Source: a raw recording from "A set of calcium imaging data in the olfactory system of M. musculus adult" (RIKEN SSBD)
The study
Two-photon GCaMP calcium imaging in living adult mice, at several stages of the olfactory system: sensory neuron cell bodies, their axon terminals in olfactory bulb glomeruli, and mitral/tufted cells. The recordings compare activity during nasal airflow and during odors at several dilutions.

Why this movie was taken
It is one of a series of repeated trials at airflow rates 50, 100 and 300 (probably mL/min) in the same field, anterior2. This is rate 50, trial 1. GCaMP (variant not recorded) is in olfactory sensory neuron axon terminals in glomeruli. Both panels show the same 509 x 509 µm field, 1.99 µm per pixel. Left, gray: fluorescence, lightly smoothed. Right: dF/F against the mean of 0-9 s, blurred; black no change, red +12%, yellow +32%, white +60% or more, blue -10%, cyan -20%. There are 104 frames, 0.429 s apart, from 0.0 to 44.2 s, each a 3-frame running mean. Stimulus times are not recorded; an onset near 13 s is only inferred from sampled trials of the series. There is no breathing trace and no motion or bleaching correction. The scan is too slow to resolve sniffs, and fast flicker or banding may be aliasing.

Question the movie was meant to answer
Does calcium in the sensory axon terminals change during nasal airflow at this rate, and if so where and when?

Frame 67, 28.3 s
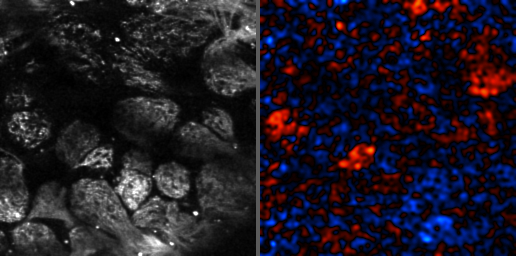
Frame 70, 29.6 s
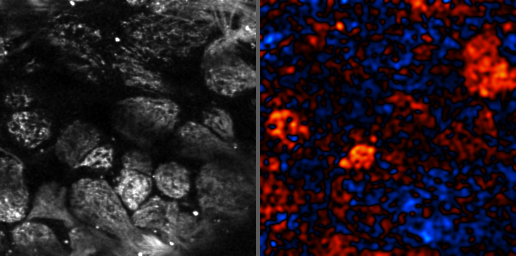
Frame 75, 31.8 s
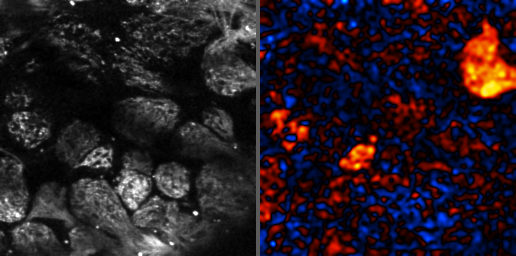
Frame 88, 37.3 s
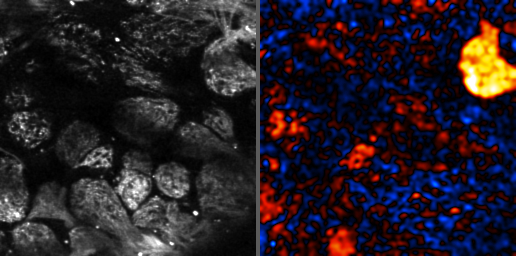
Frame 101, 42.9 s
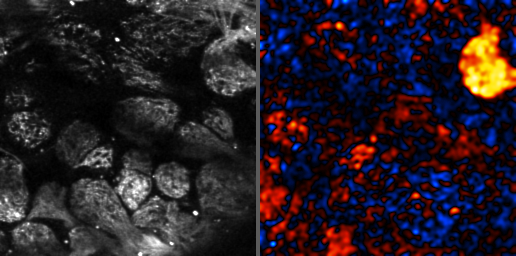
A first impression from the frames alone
Sensory terminals begin a strong, very slow calcium ramp after the probable end of airflow and stay high to the end. Seen: the glomerulus shows patches at about 27-27.5 s, fills to its border by 29.2 s, ramps to about +35% by 35.6 s and is still about +31% at 44.2 s, with a fixed outline and no flanking fall. It starts 13-14 s after the first responders and about 3 s after the inferred airflow end. From earlier notes: the delay repeats in the three other trials at this rate, and the rise stays below +5% in the single trials at rates 100 and 300. Established: terminal calcium reports presynaptic input and is expected to follow stimulus-driven firing, so a response that grows for 8-9 s and outlasts airflow is not ordinary ON input. Inference: a receptor-specific OFF or rebound response, release from presynaptic inhibition, slow recruitment by a receptor-specific process, or an odorant released by the valve or by the animal. The apparent preference for low flow would be unusual for a pure pressure response.

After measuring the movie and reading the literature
One glomerulus brightens late, probably after airflow stops
In one mouse's olfactory bulb, one cluster of smell-nerve endings brightened slowly and strongly about 12 s after its neighbours responded to nasal airflow, probably after the air had stopped, in four of six trials (three of three at the weakest flow, one of two at medium, none of one at strong).

Not testable here, and so first: the stimulus clock, a no-flow trial and variable flow duration are all missing. That the rise is caused by the end of flow is inferred, and no mechanism is tested.

A glomerulus gathers the axons of sensory neurons that share one odorant receptor. Most responders in this field brighten at about 14 s and then fade. One, about 120 µm across, stays near rest and then brightens from about 26 s, peaks near 36 s and is still well above rest at 44 s. The colour panel gives about +34% at the peak and +27% at the end, close to the first reader's values.

The change is real. Movement is 0.2 pixel or less, the surround is flat, saturation is negligible, and no disc of 144 elsewhere is as bright late on. The three-frame average cannot make an eight-second ramp in one territory. All of the glomerulus rises, and so does the neck of incoming axons. That favours spikes arriving from the nose, without proving it.

It recurs in four of six trials: three of three at rate 50, one of two at 100, none of one at 300. Half-rise falls at 30.5-30.9 s in all four. Onset is less certain: different methods differ by one to two seconds. The end of flow, read from other glomeruli, lies somewhere between about 21 and 27 s depending on unit and method, mostly before the ramp. So 'after flow' is likely, but an exact lag is not available.

Weak flow may favour the ramp, but the two rate-100 trials disagree, and field drift hints that rates were run in blocks.

I first read a small dimming during flow as suppression followed by rebound. A field-wide comparison does not support that: at rate 50 the dimming is ordinary, and the one trial with clear dimming, 100_1, has no net ramp. Deeper suppression goes with less late signal (r=+0.68, n=6). I lean to a change in odorant supply when flow stops, then an intrinsic OFF response or a delayed onset response, then presynaptic release. A +50% overshoot argues against simple clearing of odour.

In print, ventral-lateral sensory glomeruli respond after odour and to air and vacuum changes, with no off responses found dorsally (PMC6768483). Output-cell OFF responses are known and ascribed to bulb circuits (PMC13066794). What remains new is the slow ramp in sensory terminals. The probable source paper was not accessible. One glomerulus in one animal is a lead, not a mechanism.

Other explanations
All untested.
1. Intrinsic OFF response or rebound in the sensory neurons (about 20%). For: a bottom-left unit falls 20-33% in 6 of 6 trials and then overshoots (+17, +12, +5% at rate 50). Against: in the late unit dimming is clear only in 100_1, which has no net ramp; across six trials deeper suppression goes with a smaller late value (r=+0.68 late unit, +0.73 bottom-left, n=6).
2. Delayed response to flow onset, e.g. slow odorant transport (about 20%). For: fixed stimulus timing cannot separate onset from offset. Against: stronger flow should bring it earlier, and it is absent at 300.
3. Release from presynaptic inhibition (about 10%). For: terminals carry GABA-B and D2 inhibition (established). Against: neck rises; neighbours do not.
4. Animal state, breathing or chance odour (about 7%). Against: half-rise within about 0.4 s in four trials.
5. Imaging artefact (about 3%). Against: shift 0.2 px or less, flat surround.
Rate preference: suggestive only. Counts are 3/3, 1/2, 0/1, and field drift (0, 0.25, 0.8, 0.95, 1.3 px for 50_1, 50_2, 50_3, 100_1, 100_2) suggests rate blocks, confounding rate with session time (inference).

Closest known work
PMC6768483 (opened; PLoS Biol 2019) is nearest. Same: mouse sensory-neuron glomeruli, some responding after the odour ends; tested with clean air; responses to air and vacuum change, read as pressure sensing. Differs: ventral-lateral bulb, breathing-locked responses as a vacuum turns on; no off responses found in dorsal bulb. Left as new: an 8-9 s ramp in one glomerulus of field 'anterior2' (bulb side not recorded).
PMC13066794 (opened): persistent anticorrelated OFF activity in mouse bulb output cells, ascribed to bulb circuits; says sensory activity largely ceases at offset.
PMC7335155 (opened): OSN terminals, antagonism; no offset ramp in passages read.
PMC8578712 (opened): output-cell suppression largely not presynaptic.
PMC12506969 (opened): airflow discrimination; no such response in passages read.
PMC7378796 (opened): no match for my terms.
PMC6596515: not in open collection. Inagaki et al. 2020: cited only, not opened.

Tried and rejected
Tested: in-plane motion, saturation, duplicates, surround, disc nulls, tile-by-tile wave (none), neck against body, cross-trial field mismatch, raised resting fluorescence (F0 0.166, 0.157, 0.147 at 100_1, 100_2, 300_1 against 0.156-0.159; too small to hide a +50% ramp).
Withdrawn on rechecking: that the unit is demonstrably suppressed by flow at rate 50; that onset is precise to 0.1 s; that the lag after flow end is 1-2 s. Rebound proportional to suppression is not supported.
Processing: the files are 3-frame running means, which blur timing by about 0.4 s but cannot create an 8 s ramp in one territory. The baseline-division and gray black level change the size (+34% or +52%), not the presence. A single optical plane leaves slow local axial movement not fully excluded, though adjacent fibres stay constant to the eye. No raw stack was available.
Maps with a floor of 0.01 gave false blue in dark areas; not used. A check returned nothing and was rerun as; two searches were refused.

